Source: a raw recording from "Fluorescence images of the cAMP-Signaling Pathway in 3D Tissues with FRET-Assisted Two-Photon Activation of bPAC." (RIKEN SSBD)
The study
The authors fuse bPAC, a light-activated adenylyl cyclase, to mTFP1, a two-photon antenna meant to pass energy to bPAC by FRET (2pabPAC), and use it with a PKA sensor in MDCK cysts and mouse liver. Controls lack 2pabPAC or carry its Y72L mutant.

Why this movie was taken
It is one of several cyst trials with 2pabPAC. The live 3D cyst of dog kidney cells also carries Booster-PKA. Left: sensor brightness (grey). Right: smoothed acceptor/donor ratio over the baseline median, from blue (0.80) through cyan, green and yellow to red (1.35 or more); higher means more PKA activity. Channel identity is inferred. Two-photon imaging at 1040 nm; mean of 5 central planes 2 µm apart; 0.166 µm/pixel. Frames are 20 s apart within each run: 5 baseline (0-80 s), 20 after local two-photon stimulation of 3 cells (148-528 s), 10 after whole-field one-photon light, probably blue (578-758 s). One black frame marks each pause, when light was presumably given; targets, doses and exact times are unknown. Motion and bleaching are uncorrected, so the ratio may drift.

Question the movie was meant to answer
Does PKA activity change after local two-photon or whole-field light, and if so where and when?

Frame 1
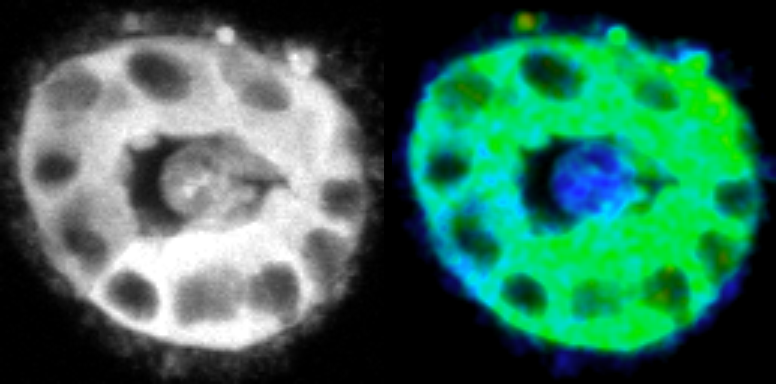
This MDCK cyst is a living epithelial shell: a single layer of kidney cells with their apical faces toward a central lumen and their basal faces outward. Booster-PKA fills the cytoplasm and is dim in the oval nuclei, as expected if the sensor is largely kept out of them. Cells differ in sensor brightness, probably through unequal expression, but the ratio largely corrects for this. Inside the lumen lies a rounded, granular body with a much lower ratio, probably an extruded or dying cell; its value need not report normal PKA signalling.

In these cells, cAMP made by adenylyl cyclase binds PKA's regulatory subunits and unleashes its catalytic subunits, which phosphorylate targets including the sensor, raising FRET. Phosphodiesterases and phosphatases oppose this. Here 2pabPAC supplies a light-driven cyclase, so the experiment asks whether exciting three cells raises PKA activity there alone or also in neighbours, and whether the whole cyst responds to later whole-field light.

Before stimulation, no cell stands out as strongly active. The wall is only mildly uneven, about 5% lower along one flank and slightly higher on the opposite one. Because the ratio is scaled to this cyst's own baseline, it cannot show whether resting PKA activity is truly low; in neurons, bPAC raises the resting Booster-PKA signal even in the dark (PMC8522238).

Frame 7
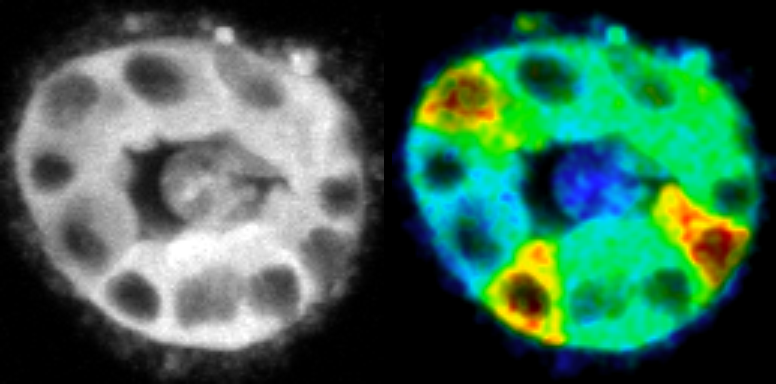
Three separate wall cells have switched on PKA, almost certainly the targets of the two-photon light: the ratio, steady apart from a 2% downward drift through baseline, is about 0.20-0.24 above that of unstimulated wall in the first frame after the pause. 2pabPAC probably made cAMP there, freeing PKA's catalytic subunits to phosphorylate Booster-PKA. The rise itself fell within the unrecorded pause, so its speed is unknown.

In two of the cells the response extends from the basal to the apical side, so cAMP or active PKA has probably spread through the cytoplasm. The third is strongest around its nucleus and weaker toward the lumen, perhaps because averaged planes mix in a neighbour. Next to two of the cells, neighbours stay within about 0.01 of their baseline excess; beside the third there is at most a rise of about 0.03, small enough to be blur. MDCK cells can pass PKA activation to neighbours through PGE2 (PMC10945702), but no such wave is evident here.

Sensor brightness drops 7-11% in the responders against about 2% in the unstimulated wall. This could be donor quenching as FRET rises, or local bleaching. Two cysts without 2pabPAC show no patch of raised ratio after their local light, so a light artefact alone is unlikely.

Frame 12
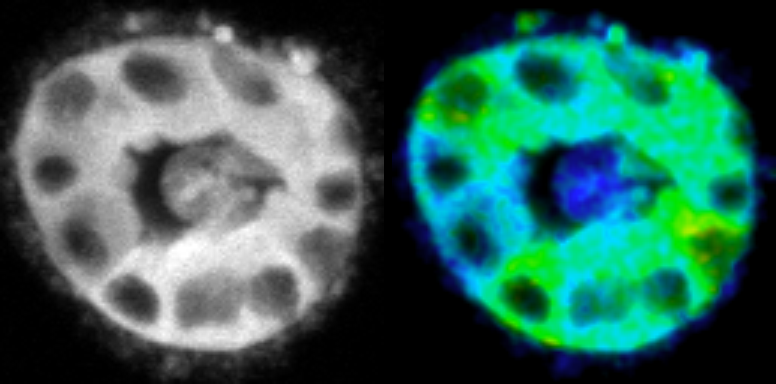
The three targeted cells are shutting PKA signalling down: over about 100 s their excess over unstimulated wall falls from 0.20-0.24 to 0.08-0.09, dropping fastest at first. About two-fifths of the response remains at 232 s. cAMP synthesis by 2pabPAC has probably stopped. Phosphodiesterases would then clear the cAMP, PKA would re-form its inactive holoenzyme, and phosphatases would reset the sensor. The ratio shows only the combined result, but in neurons given a flash, bPAC-driven cAMP signals halve within about 10 s while PKA activity driven by a related bPAC takes about 10 min to return to baseline (PMC8522238). The half-time of 75-80 s here may therefore be set more by sensor dephosphorylation or PKA shut-off than by bPAC itself.

The cells recover in parallel, each keeping 36-41% of its starting excess. The one with the highest absolute ratio also had a slightly higher baseline. Nuclear and cytoplasmic regions decline together, with no consistent nuclear lag.

Neighbours show no delayed rise, only a slight downward drift, so the signal appears to end within the cells that made it. The responders' brightness catches up with the rest of the wall as the ratio falls. That fits donor quenching being relieved better than bleaching, and this reversibility argues against lasting photodamage.

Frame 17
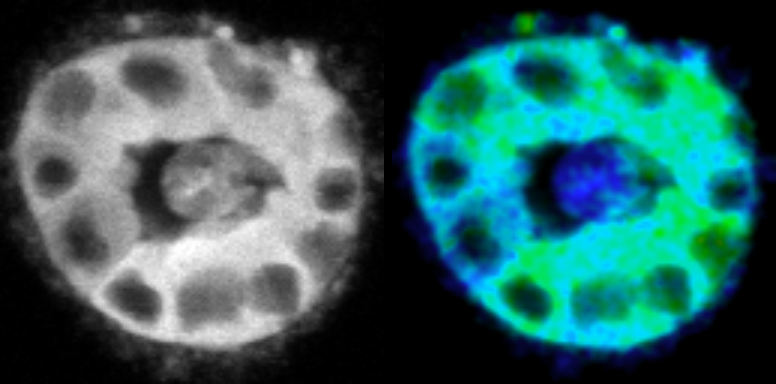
The three stimulated cells are still returning to rest: what remains of their PKA excess falls from 0.08-0.09 to 0.03-0.04 over about 100 s. The absolute fall is slower only because less is left. The proportional rate is unchanged, again halving about every 75-85 s, so one slow step, perhaps sensor dephosphorylation or PKA re-inhibition, could govern the whole recovery. A separate late phase need not be invoked.

All three cells keep similar small excesses at 337 s. One still has the highest absolute ratio, but it began with a slightly higher baseline, and part of the excess seen around its nucleus was there before stimulation. After each region's own baseline is allowed for, nuclei and cytoplasm fade together within the noise of the sparse nuclear sensor.

Unstimulated cells also slip about 0.02 lower, so part of the targeted cells' decline is probably sensor bleaching or drift rather than PKA shutting off; their excess over neighbours is the safer measure. No neighbour shows a delayed rise, so within this plane and the sensor's sensitivity the response stayed cell-confined throughout its course.

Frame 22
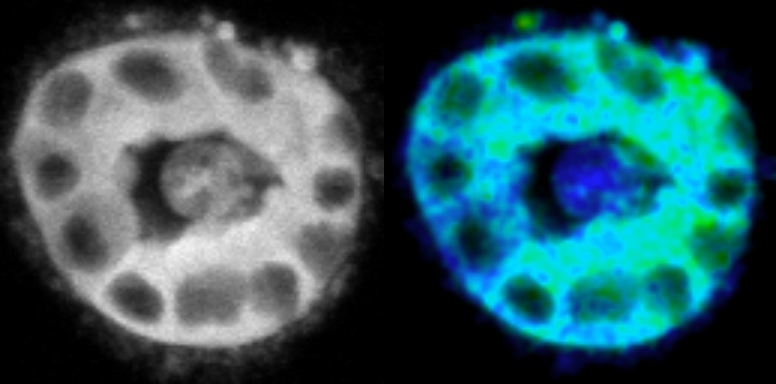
The cyst is now essentially at rest: by 442 s the three stimulated cells exceed the unstimulated wall by only about 0.01, and none clearly stands out. PKA has probably returned to its resting holoenzyme balance in the targeted cells, with phosphodiesterases and phosphatases having cleared the last added cAMP and sensor phosphorylation. Spots over nuclei flicker, as expected where sensor is sparse. The slight excess along one flank is a standing difference already present at baseline.

The ratio still slips slightly in stimulated and unstimulated cells alike. A decline shared this way fits unequal bleaching of the sensor's two fluorophores better than the end of a local response. Cysts without 2pabPAC also drift down, and across the cysts compared the drift is generally larger where the sensor dims more. A small cyst-wide fall in tonic PKA activity cannot be excluded.

No cell switches PKA on again, so repeated 1040 nm imaging apparently does not drive 2pabPAC enough to detect, although the drift could hide a weak effect. The wall and nuclei keep their arrangement, consistent with healthy cells.

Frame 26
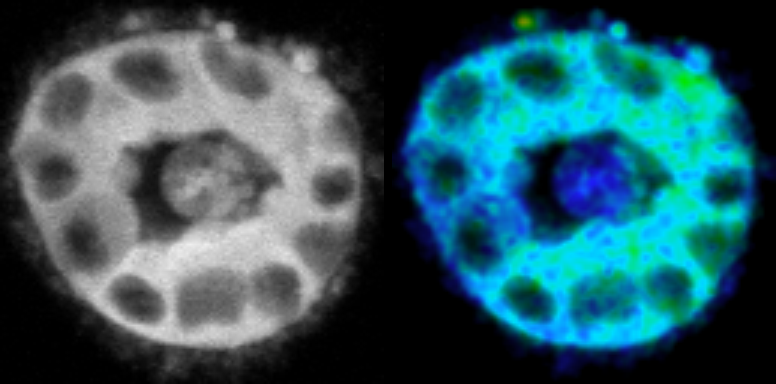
The cyst stays at rest, with no cell switching PKA on or showing a further directed fall beyond slight drift. Low cAMP synthesis is probably balanced by phosphodiesterases, while phosphatases keep the sensor mostly unphosphorylated.

Small differences between regions persist. One flank's cells, including one bulging into the lumen, remain lowest. A basal patch on the opposite side stays slightly high. Both echo the baseline pattern, so neither is a residue of the local stimulation. They could reflect different tonic PKA activity or a fixed optical or sensor offset; the ratio cannot separate these. The spots over nuclei come and go, as expected from sparse sensor.

With light-driven cAMP production apparently over and bPAC known to recover in darkness, the enzyme is probably ready to be excited again. This plateau, about 7% below the opening ratio, is therefore the right reference for the whole-field light.

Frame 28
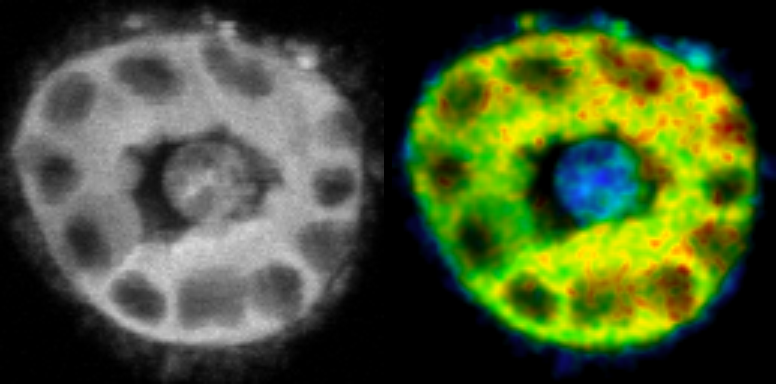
Whole-field light has switched on PKA across the epithelium: in this first frame after the pause, every visible wall cell has risen well above the resting plateau, by about 0.25 on average, on both the apical and basal sides. 2pabPAC has probably been excited in all these cells at once, flooding them with cAMP, although the rise itself was again unrecorded.

Cells that stayed silent after the local light now respond, so their earlier silence reflects confined stimulation and little cAMP spread, not an inability to signal or a dead sensor. The three previously targeted cells reach the same level as the rest, so they can be driven again.

The low flank, including the cell bulging into the lumen, climbs nearly as much, by about 0.22, but stays lowest. Roughly half or more of its deficit was there before.

Sensor brightness drops about 10% in the wall but only about 2% in the luminal body, whose ratio rises by about 0.06. Two cysts lacking 2pabPAC show neither a ratio rise nor this dimming after their whole-field light. The wall's response therefore probably needs 2pabPAC, with the dimming fitting donor quenching by FRET rather than bleaching. The body's rise could be wall signal blurred into it or a weak response of its own.

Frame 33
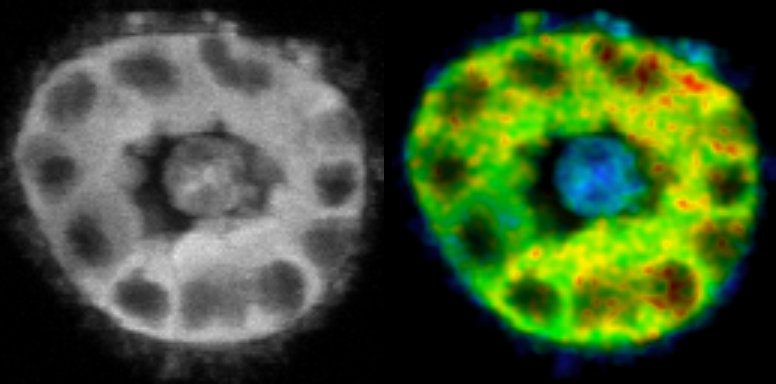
The cyst's PKA response holds near its peak and is only beginning to subside. The wall stays almost level until about 611 s, then edges down, and by 674 s it has lost only about a tenth of its rise. The three locally stimulated cells had lost about three-fifths of their excess over a similar time. Whole-field light may have made enough cAMP to keep PKA or the sensor near saturation, so that early cAMP breakdown hardly shows; continued cAMP production could do the same.

The low flank, including the cell bulging into the lumen, falls furthest, but it too keeps about four-fifths of its rise and remains far above its resting level. The opposite basal side, where a slight excess was already present before this light, stays highest. Cells may differ in 2pabPAC dose or phosphodiesterase activity, though the older offset contributes too.

The luminal body's ratio climbs a little further to about 632 s before easing, so it does not simply follow the wall. A lasting light-induced shift of the sensor is unlikely to explain the wall's plateau, because two cysts without 2pabPAC show no rise after their whole-field light.

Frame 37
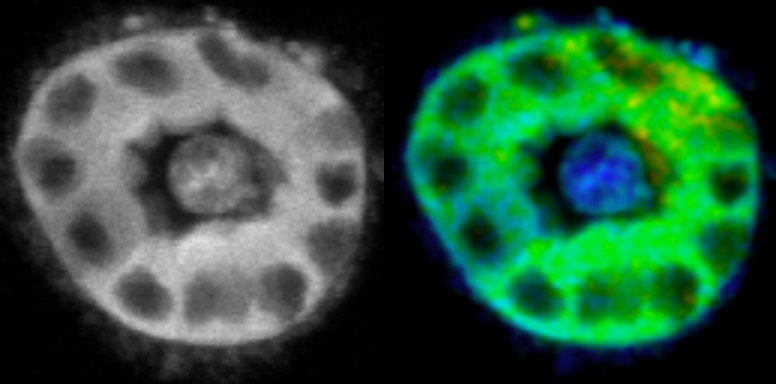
The wall cells are now shutting PKA signalling down in earnest: after the long plateau the ratio falls by nearly 0.03 per frame across the epithelium. By 758 s many cells are near their opening ratio, but this is still about 0.12 above the lowered plateau that preceded the light. Nearly half of the response therefore remains. Phosphodiesterases are probably clearing the remaining cAMP while phosphatases reset the sensor. Nuclei and cytoplasm fall together. A plateau followed by a faster fall is what would be seen if cAMP had first to drop below a saturating level, though the movie does not measure cAMP.

Recovery remains staggered. The low flank keeps only about a third of its rise, the flank opposite more than half. That opposite flank stays highest, from basal side to apical edge, beyond the small patch seen before this light. More 2pabPAC or slower cAMP breakdown there could explain it, but this movie cannot tell which.

The luminal body's ratio also falls, mostly between 695 and 758 s, so its change is largely reversible. Sensor brightness recovers slightly in the wall, as expected if donor quenching is relieved. Recording ends before full return, with the cyst's architecture intact.

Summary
In this MDCK cyst, 2pabPAC probably makes cAMP when excited, freeing PKA's catalytic subunits to phosphorylate Booster-PKA. Phosphodiesterases and phosphatases then return the system toward rest. Before light, no cell stands out and the wall is only mildly uneven. In the first frame after the local-light pause (labelled 126 s, 148 s by the background schedule), three separate wall cells have raised PKA activity, 0.20-0.24 in ratio above unstimulated wall, while adjoining cells stay near baseline. Their excess decays in parallel with a half-time of about 75-80 s: about two-fifths remains at 232 s and almost none by 442 s, as the whole cyst's ratio drifts about 7% lower. In the first frame after whole-field light (labelled 568 s, 578 s by the schedule), PKA activity is raised by about 0.25 throughout the wall, including cells silent before, and least along one flank. This response stays near its peak until about 611 s, has lost only a tenth by 674 s, then falls faster. By 758 s many cells are near their opening ratio but still about 0.12 above the pre-light plateau, and the flank opposite the low one is highest.

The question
Yes, PKA activity appears to change after both stimuli. Local light raises it in three cells, with no clear neighbour response (126-337 s); whole-field light raises it across the visible wall (568 s onward). The movie answers clearly where and roughly when the sensor responds, but only partly why. Both rises fall in unrecorded pauses, so onset speed and any very brief spread are lost. Target positions are inferred from the response. Drift, which generally grows with sensor dimming and also occurs without 2pabPAC, complicates late values. Two cysts lacking 2pabPAC show no local or whole-field rise, whereas two other 2pabPAC cysts show both, so the changes very probably need 2pabPAC. Whether the controls received equal light doses is not stated, and the Y72L control was not examined here.

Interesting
1. One flank responds least and settles first, while the opposite flank stays high at 758 s, keeping more than half of its rise against about a third. Cells may differ in 2pabPAC dose or phosphodiesterase activity. The pattern is clear, but its cause is uncertain because an offset existed before any light. Measure 2pabPAC per cell and repeat with a phosphodiesterase inhibitor.

2. The local response starts to decay at once, but the whole-field response sits on a plateau before falling (568-674 s). Whole-field light may have pushed cAMP above the level that saturates PKA or the sensor. Confidence is moderate: another 2pabPAC cyst shows a similar plateau, but a third falls sooner. Vary the whole-field dose and image cAMP directly beside PKA activity.

3. The gap around the luminal body does not open when PKA switches on at 568 s, but it looks somewhat wider at 758 s. In other work, cAMP drives chloride and fluid secretion into MDCK cyst lumens (PMC3594167), so slow secretion is possible. Confidence is low: the change is modest, the cyst shifts slightly, and focus drift or movement of the body could explain it. Measure lumen volume in full stacks for longer, with Y72L and a CFTR inhibitor as controls.

